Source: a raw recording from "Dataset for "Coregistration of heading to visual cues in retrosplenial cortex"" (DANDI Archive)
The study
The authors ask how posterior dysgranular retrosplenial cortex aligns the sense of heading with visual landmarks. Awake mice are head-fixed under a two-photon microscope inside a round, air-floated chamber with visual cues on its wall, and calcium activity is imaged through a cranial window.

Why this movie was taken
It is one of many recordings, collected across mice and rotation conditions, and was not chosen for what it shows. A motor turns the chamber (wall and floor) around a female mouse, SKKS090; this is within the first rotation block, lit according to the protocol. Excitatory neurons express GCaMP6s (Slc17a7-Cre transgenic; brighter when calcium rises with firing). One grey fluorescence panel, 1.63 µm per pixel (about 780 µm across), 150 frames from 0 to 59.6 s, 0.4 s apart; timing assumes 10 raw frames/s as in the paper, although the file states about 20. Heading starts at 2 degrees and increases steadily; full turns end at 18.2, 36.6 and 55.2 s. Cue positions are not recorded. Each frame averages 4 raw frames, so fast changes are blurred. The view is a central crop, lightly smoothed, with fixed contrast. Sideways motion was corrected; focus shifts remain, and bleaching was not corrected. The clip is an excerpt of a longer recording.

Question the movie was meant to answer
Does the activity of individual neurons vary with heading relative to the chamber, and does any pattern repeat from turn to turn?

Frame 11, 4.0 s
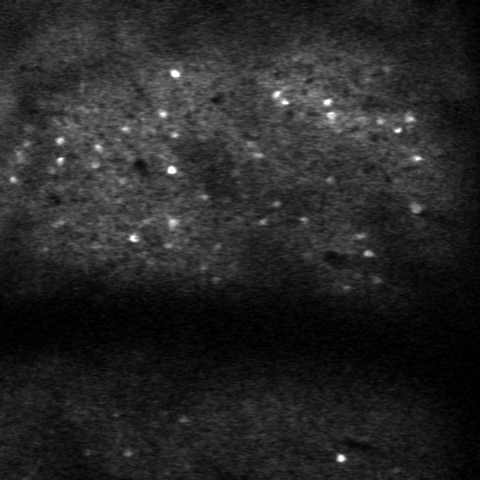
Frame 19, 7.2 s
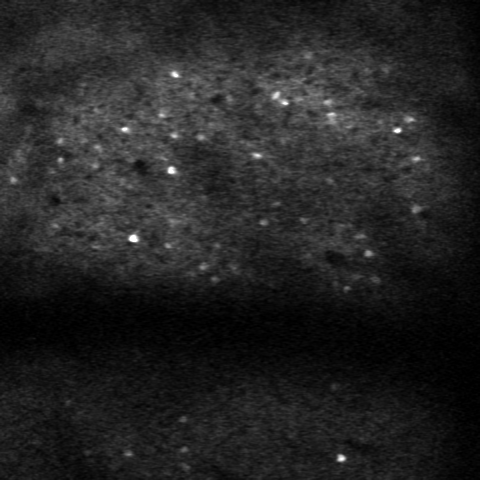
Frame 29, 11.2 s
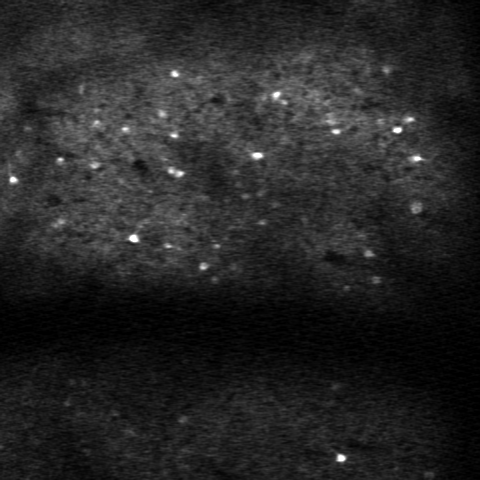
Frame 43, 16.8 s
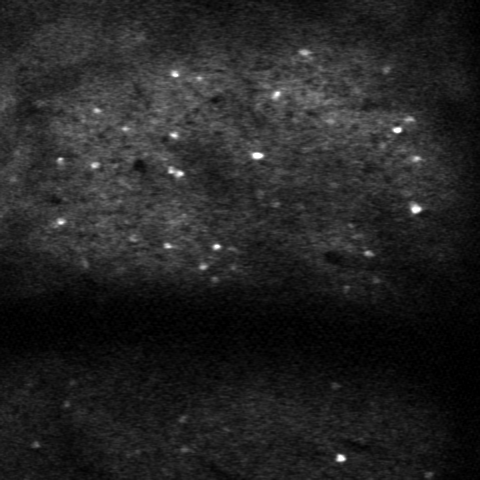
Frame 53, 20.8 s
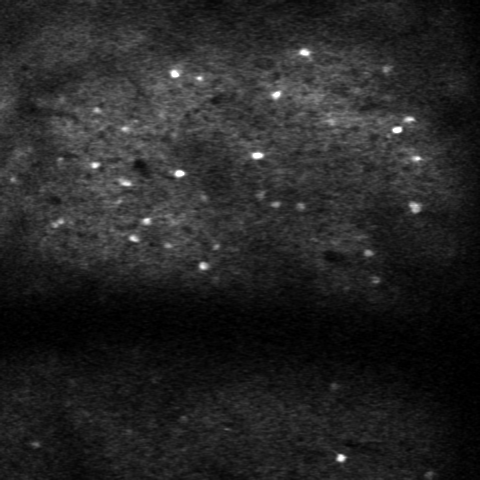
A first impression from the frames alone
A group of excitatory neurons active near 4 s is largely reassembled near 47 s, at a different heading. Seen: at 4.0 to 4.8 s (about 80 to 95 degrees) these scattered cells are active together. During most of turn two the set is broken up: the upper-right pair is nearly silent and the outer soma of the touching pair is mostly dim. At 46.4 to 47.6 s (about 190 to 213 degrees) most of the set is active again, in roughly the same combination. The notes track members singly and do not describe the combination returning. The headings differ by more than 100 degrees and are not opposite, so neither a single preferred heading nor a clean half-turn symmetry predicts the match. Inference: a co-active ensemble may be recruited by an internal or behavioural event such as arousal, movement or a landmark-triggered response. A return of the imaging plane to its early depth is the main rival, although the top-left soma and the soma across the midline, bright at 4 s, are dim at 47 s, so the whole plane is not restored.

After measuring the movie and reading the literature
Seven chosen cells re-brighten, but not one ensemble
Most of seven picked brain cells that were bright near 4 s are bright together again near 47 s, but that moment is a field-wide surge in which up to 40 of 140 cells rise, and the population as a whole returns to its early pattern hardly more than its level of activity predicts.

The first reader saw scattered retrosplenial neurons glow together near 4 s and again near 47 s, and proposed an ensemble recruited by an internal event. Two tests that this needs came out against it, and one could not be run. The whole population does not return: among 140 clear cells the two patterns correlate at -0.21, no better than shifted traces, and at 0.02 once slow drift is removed. Seven cells are strongly active at both times, where 9.1 would be expected from the counts. Aligning the windows as well as possible gives 12, or 1.19 times expectation, high for distant pairs in a drifting population but not a reassembly. The test can see one: splicing in the early pattern at 30% strength gives 0.36. Alignment with body or pupil video was impossible, as none was supplied.

The named cells themselves are mostly as described. Six of seven rise around 46.8 s and the seventh was already on; the left-edge cell was only middling at 4 s. A blind ranking puts six of them in the top 12 of 140.

What stands out is that 47 s is a field-wide event. At 46.4 s, 40 of 140 cells rise, the most in the clip, against a median of 8.5. Background fluorescence jumps 5.4 robust SD, also across the midline. Choosing cells bright at 4 s from such a crowd would give much of what was reported. At 4 s there was no such surge, so the two moments are not two instances of one event. Running is known to modulate these neurons, but the cause here is untested, and a small tissue movement is possible since texture also departs then.

Evidence against this plain reading is that the seven co-vary outside both moments (p 0.0007 detrended, 0.017 raw), and weakly in a second recording of the field (p 0.03 detrended, 0.31 raw). Their mean also has a half-turn rhythm (p 0.03; p 0.01 with matched selection), recalling the two-peaked cells of the source paper. Yet no single one of the seven shows it, only 7 of 140 cells do, as chance gives, it weakens without drift removal, and it is absent in the second recording.

The early imaging depth has not returned. Averaging four frames blurs onsets but cannot create seconds-long responses; rigid registration leaves focus changes, which could contribute at 47 s; and a 60 s excerpt holding three turns and one surge is too short to settle recurrence. The result is ordinary: a selected subset meeting one surge.

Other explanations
(a) Loose half-turn landmark drive, about 20%. For: the seven-cell mean, with both moments left out, has a half-turn component (0.62; p 0.03 vs shifts, 0.04 vs random sets; p 0.01 vs a null with matched selection); peaks at 88, 256, 85 degrees; best detrended later matches to 4 s are 22.8 s (101 deg) and 48.8 s (247 deg). Against: 0 of 7 cells pass singly; 7 of 140 cells pass at p<0.05, exactly chance; the p value depends on drift removal (0.14 with none, 0.02-0.10 over four filter widths); it is absent in the same-field recording (p 0.72). A less strict test over the whole clip gave 21% of cells for the half turn and 18% for the full turn. The 47 s onset (192 deg) is 60-70 deg early; 30 and 42 s peaks are weak. Cue layout unknown.
(b) Recurrent internal or arousal-recruited ensemble as proposed, about 15%. For: held-out co-variation, weak repeat in 1 of 1 same-field movie. Against: no whole-population return; no surge at 4 s.
(c) Return of the early depth, about 5%. Against: background texture correlates at -0.08 between the two times. A brief focus or movement change at 47 s is not excluded: texture departs from its mean at 46.8-48.4 s, two bright cells dim, and 12-26 cells fall around then.

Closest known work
Nearest opened: PMC7438634 (passages): single excitatory retrosplenial neurons are modulated by visual position and by running, a known candidate cause of the surge; no rotating chamber.
PMC10082791 (opened): same data; half-turn bimodal cells averaged over turns.
PMC8376248 (passages): recurring co-active ensembles in mouse visual cortex; different area, no heading.
PMC9761682 and PMC6055052 (not opened, abstract openings only): symmetry-driven and bidirectional retrosplenial tuning.
Left as new: only the description of one surge in one clip.

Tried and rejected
Half-turn rhythm as the main explanation, held in my first draft: demoted after 0 of 7 cells, 7 of 140 cells and the second recording failed. Whole-population correlation with and without drift removal (15, 16); texture match for depth (15, 17); active-set overlap at four thresholds (17; 12 vs 16.5, 7 vs 9.1, 4 vs 6.3, 2 vs 3.3 expected); similarity against heading difference in six movies (16), with small bumps near 540, 720 and 900 deg in the main movie that do not repeat consistently elsewhere. Block-permuted locking (18) replaced by held-out tests (24, 30). A check was a syntax error.

